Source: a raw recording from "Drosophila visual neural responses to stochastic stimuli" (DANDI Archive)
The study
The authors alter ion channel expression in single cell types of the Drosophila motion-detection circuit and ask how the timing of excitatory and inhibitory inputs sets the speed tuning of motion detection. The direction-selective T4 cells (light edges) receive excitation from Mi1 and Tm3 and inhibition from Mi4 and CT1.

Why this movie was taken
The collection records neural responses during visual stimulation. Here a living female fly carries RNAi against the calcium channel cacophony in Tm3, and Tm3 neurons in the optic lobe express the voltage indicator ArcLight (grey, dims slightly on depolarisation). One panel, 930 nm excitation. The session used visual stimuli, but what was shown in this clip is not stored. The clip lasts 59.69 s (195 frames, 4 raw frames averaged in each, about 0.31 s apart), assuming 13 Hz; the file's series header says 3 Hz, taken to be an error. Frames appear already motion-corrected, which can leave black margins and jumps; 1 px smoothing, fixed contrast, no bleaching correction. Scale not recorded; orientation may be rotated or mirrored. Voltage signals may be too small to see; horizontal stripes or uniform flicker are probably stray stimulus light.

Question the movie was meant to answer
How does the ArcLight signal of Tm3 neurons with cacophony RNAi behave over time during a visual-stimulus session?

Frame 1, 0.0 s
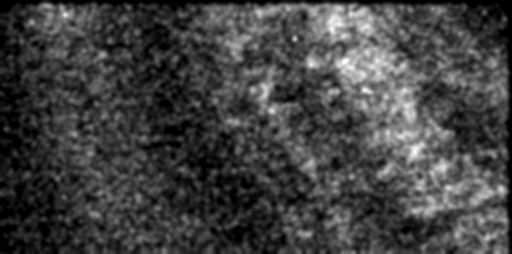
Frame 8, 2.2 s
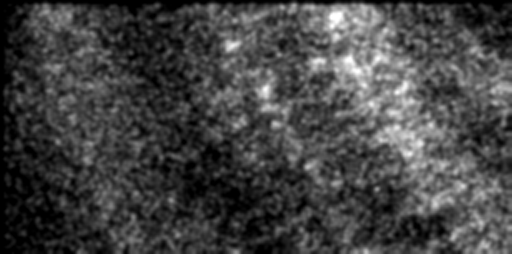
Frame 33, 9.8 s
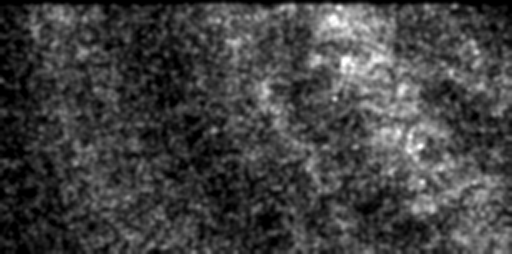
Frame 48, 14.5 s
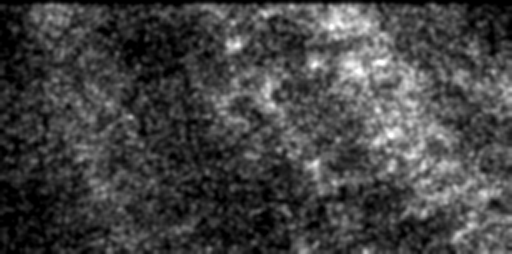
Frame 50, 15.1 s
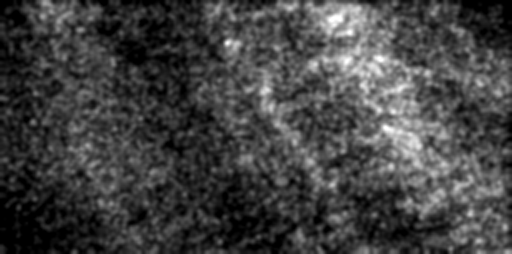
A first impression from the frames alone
Tm3 keeps a 10 s voltage-like cycle despite cacophony RNAi. Level averages in the notes fall by about 4 to 8% near 6, 16, 26, 36, 46 and 57 s and recover between falls; single frames do not show this. ArcLight dims on depolarisation, so many Tm3 columns probably depolarise together once per cycle. Tm3 voltage should depend mainly on its synaptic input, so cacophony loss could spare it while reducing transmitter release. The movie cannot test release, and RNAi efficiency is unknown. A stimulus-locked change of focus is not fully excluded.

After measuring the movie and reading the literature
Repeated 10 s dimming in Tm3 voltage-sensor signal
In all three flies examined that carried RNAi against one calcium channel in a visual neuron type, the neurons' voltage sensor dims about every 10 seconds, most likely as an ordinary response to a repeated visual stimulus; the recordings cannot show whether losing the channel matters.

Tm3 neurons carry light-edge signals to the motion-detecting T4 cells. Here they express a dimming voltage sensor and RNAi against the presynaptic calcium channel cacophony. The first reader saw the label dim every 10 s and proposed that Tm3 voltage is kept despite channel loss.

What cannot be tested comes first: there is no stimulus record, driver-matched control, RNAi efficiency, voltage-insensitive marker or release measure.

The dimming itself is real. In the main movie 6 of 6 falls are present, and an open 4-20 s scan picks 10.0 s. The dense and thin bands fall by about 5% on average; the broad dim band by only 2.9%. The drop takes one or two frames and relaxes over a few seconds.

It is not special to this fly. All six movies pick a period of 9.9-10.2 s, significant in 5 of 6 (3 of 3 cacophony RNAi, 2 of 3 slowpoke RNAi). The three cacophony clips fall at nearly the same clip time, and their starts differ by zero or about four cycles (record). That points to a session schedule, hence to the visual stimulus: inference. The slowpoke waveforms differ, for reasons not known.

Artefacts. Stray light should add equal counts to dark areas; the dark change is only 0.05-0.17 of the labelled change in six movies. In the main movie motion explains almost nothing, and the dim-phase image is a scaled copy of the label, not a shifted or blurred one. Against this reading, in rec_15982455 motion and image contrast follow the cycle in part, and its dark pixels cycle too. Uniform gain would fit the main movie but not that one, where dimmer layers change more than the brightest. Axial focus is not measured. Frame averaging cannot make the cycle, though aliasing of a signal near 13 Hz at raw sampling is not excluded. The time scale assumes 13 Hz.

Is it voltage? ArcLight also dims with acidity. The quick fall favours voltage, which I put at about 70% as main source.

The boldest claim kept is that labelled Tm3 tissue dims on a shared ~10 s cycle in 3 of 3 flies carrying the cacophony RNAi label. Nothing is claimed about the channel: normal response, reduced response and failed RNAi look alike.

The source paper could not be opened; its abstract implies that responses under such manipulation were the purpose of the recordings. The nearest opened paper, PMC10256145, shows stimulus-locked Tm3 calcium responses and describes switching-contrast noise used by overlapping authors, a plausible but unverified stimulus. This is an ordinary evoked response, useful as a data check.

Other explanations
1. Stimulus-evoked pH change: ArcLight's pHluorin dims on acidification. The fall within 0.3-0.6 s favours voltage for the onset; a slow pH part is not excluded. About 15% as main cause.
2. Stimulus-locked focus change or motion, about 7%. Main: dx and dy carry almost none of the cycle (R2 0.016, 0.007), amplitude 1.92% after motion regression against 1.96%. The change scales with fine label structure and fits only 0.07 px shift, with no blurring. Against me: in rec_15982455 dx covaries (R2 0.11), structural similarity (R2 0.30) and contrast (R2 0.125) follow the cycle, and amplitude falls from 4.14 to 3.43% after motion regression; the fit there includes 0.34 px shift and some blur. Axial motion cannot be measured directly.
3. Stray light: should add equal counts everywhere. Dark-to-labelled count change is 0.05-0.17 across 6 movies, where 1 is expected. Rejected, under 2%. Against: dark pixels of rec_15982455 do cycle (4.5 counts, noise 0.8), plausibly out-of-focus label.
4. Laser or detector gain, about 4%. In the main movie gain plus offset would fit. In rec_15982455 the brightest band falls 6.5% but dimmer layers 10.3-10.7%, which uniform gain does not predict.
5. Rhythm not linked to stimulus: under 3%, given the shared period.
6. Aliasing of a fast signal: see tried_and_rejected, about 2%.

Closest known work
Nearest opened: PMC10256145, Tm3 GCaMP responses in M10 to 1 s luminance steps. Same: stimulus-locked Tm3 response under two-photon. Different: calcium indicator, known stimulus, single-cell ROIs, no RNAi. What is left as new is only an uncontrolled population ArcLight trace in flies labelled cac RNAi.
PMC7003801 (Matulis 2020, overlapping authors; not openable): described in PMC10256145 as full-field binary noise switching between low and high contrast. A plausible stimulus here; switch times not seen.
PMC9474608 (source, not openable).
PMC4243710 and PMC5606228 (not openable): leads only.
PMC13643278 (passages opened): Cac could not be tagged endogenously; overexpressed Cac mapped to synapses and, likely as an artefact, somata. No Tm3 voltage test.
PMC4603945 (passages opened): ArcLight's pH sensitivity, in plants.

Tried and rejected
Processing as cause. Averaging 4 raw frames lets through only 2-4% of signals near 3.25, 6.5 or 9.75 Hz, but a signal 0.1 Hz away from 13 Hz would alias fully (transfer 0.999); this happens at raw sampling and is not excluded. Display contrast is fixed and was inverted; bleaching was removed by a quadratic. A 60 s excerpt holds six cycles, so constancy over the session is unknown. Period in seconds assumes 13 Hz: what is measured is about 131 raw frames, or about 44 s if the 3 Hz header were right.
Also tried: residuals after removing cycle and harmonics are uncorrelated between flies (|r| at most 0.16), so no finer shared stimulus structure was found. Frame-to-frame variance is not higher in the dim half (main 0.019 dim, 0.027 bright). Template from two cac flies against main: r=0.50 but 13th of 195 circular lags, weak because the template is periodic. For the bright 20% of pixels alone, rec_15982746 peaks at 19.2 s. Cac against slo was not compared: session times and protocol lengths differ.

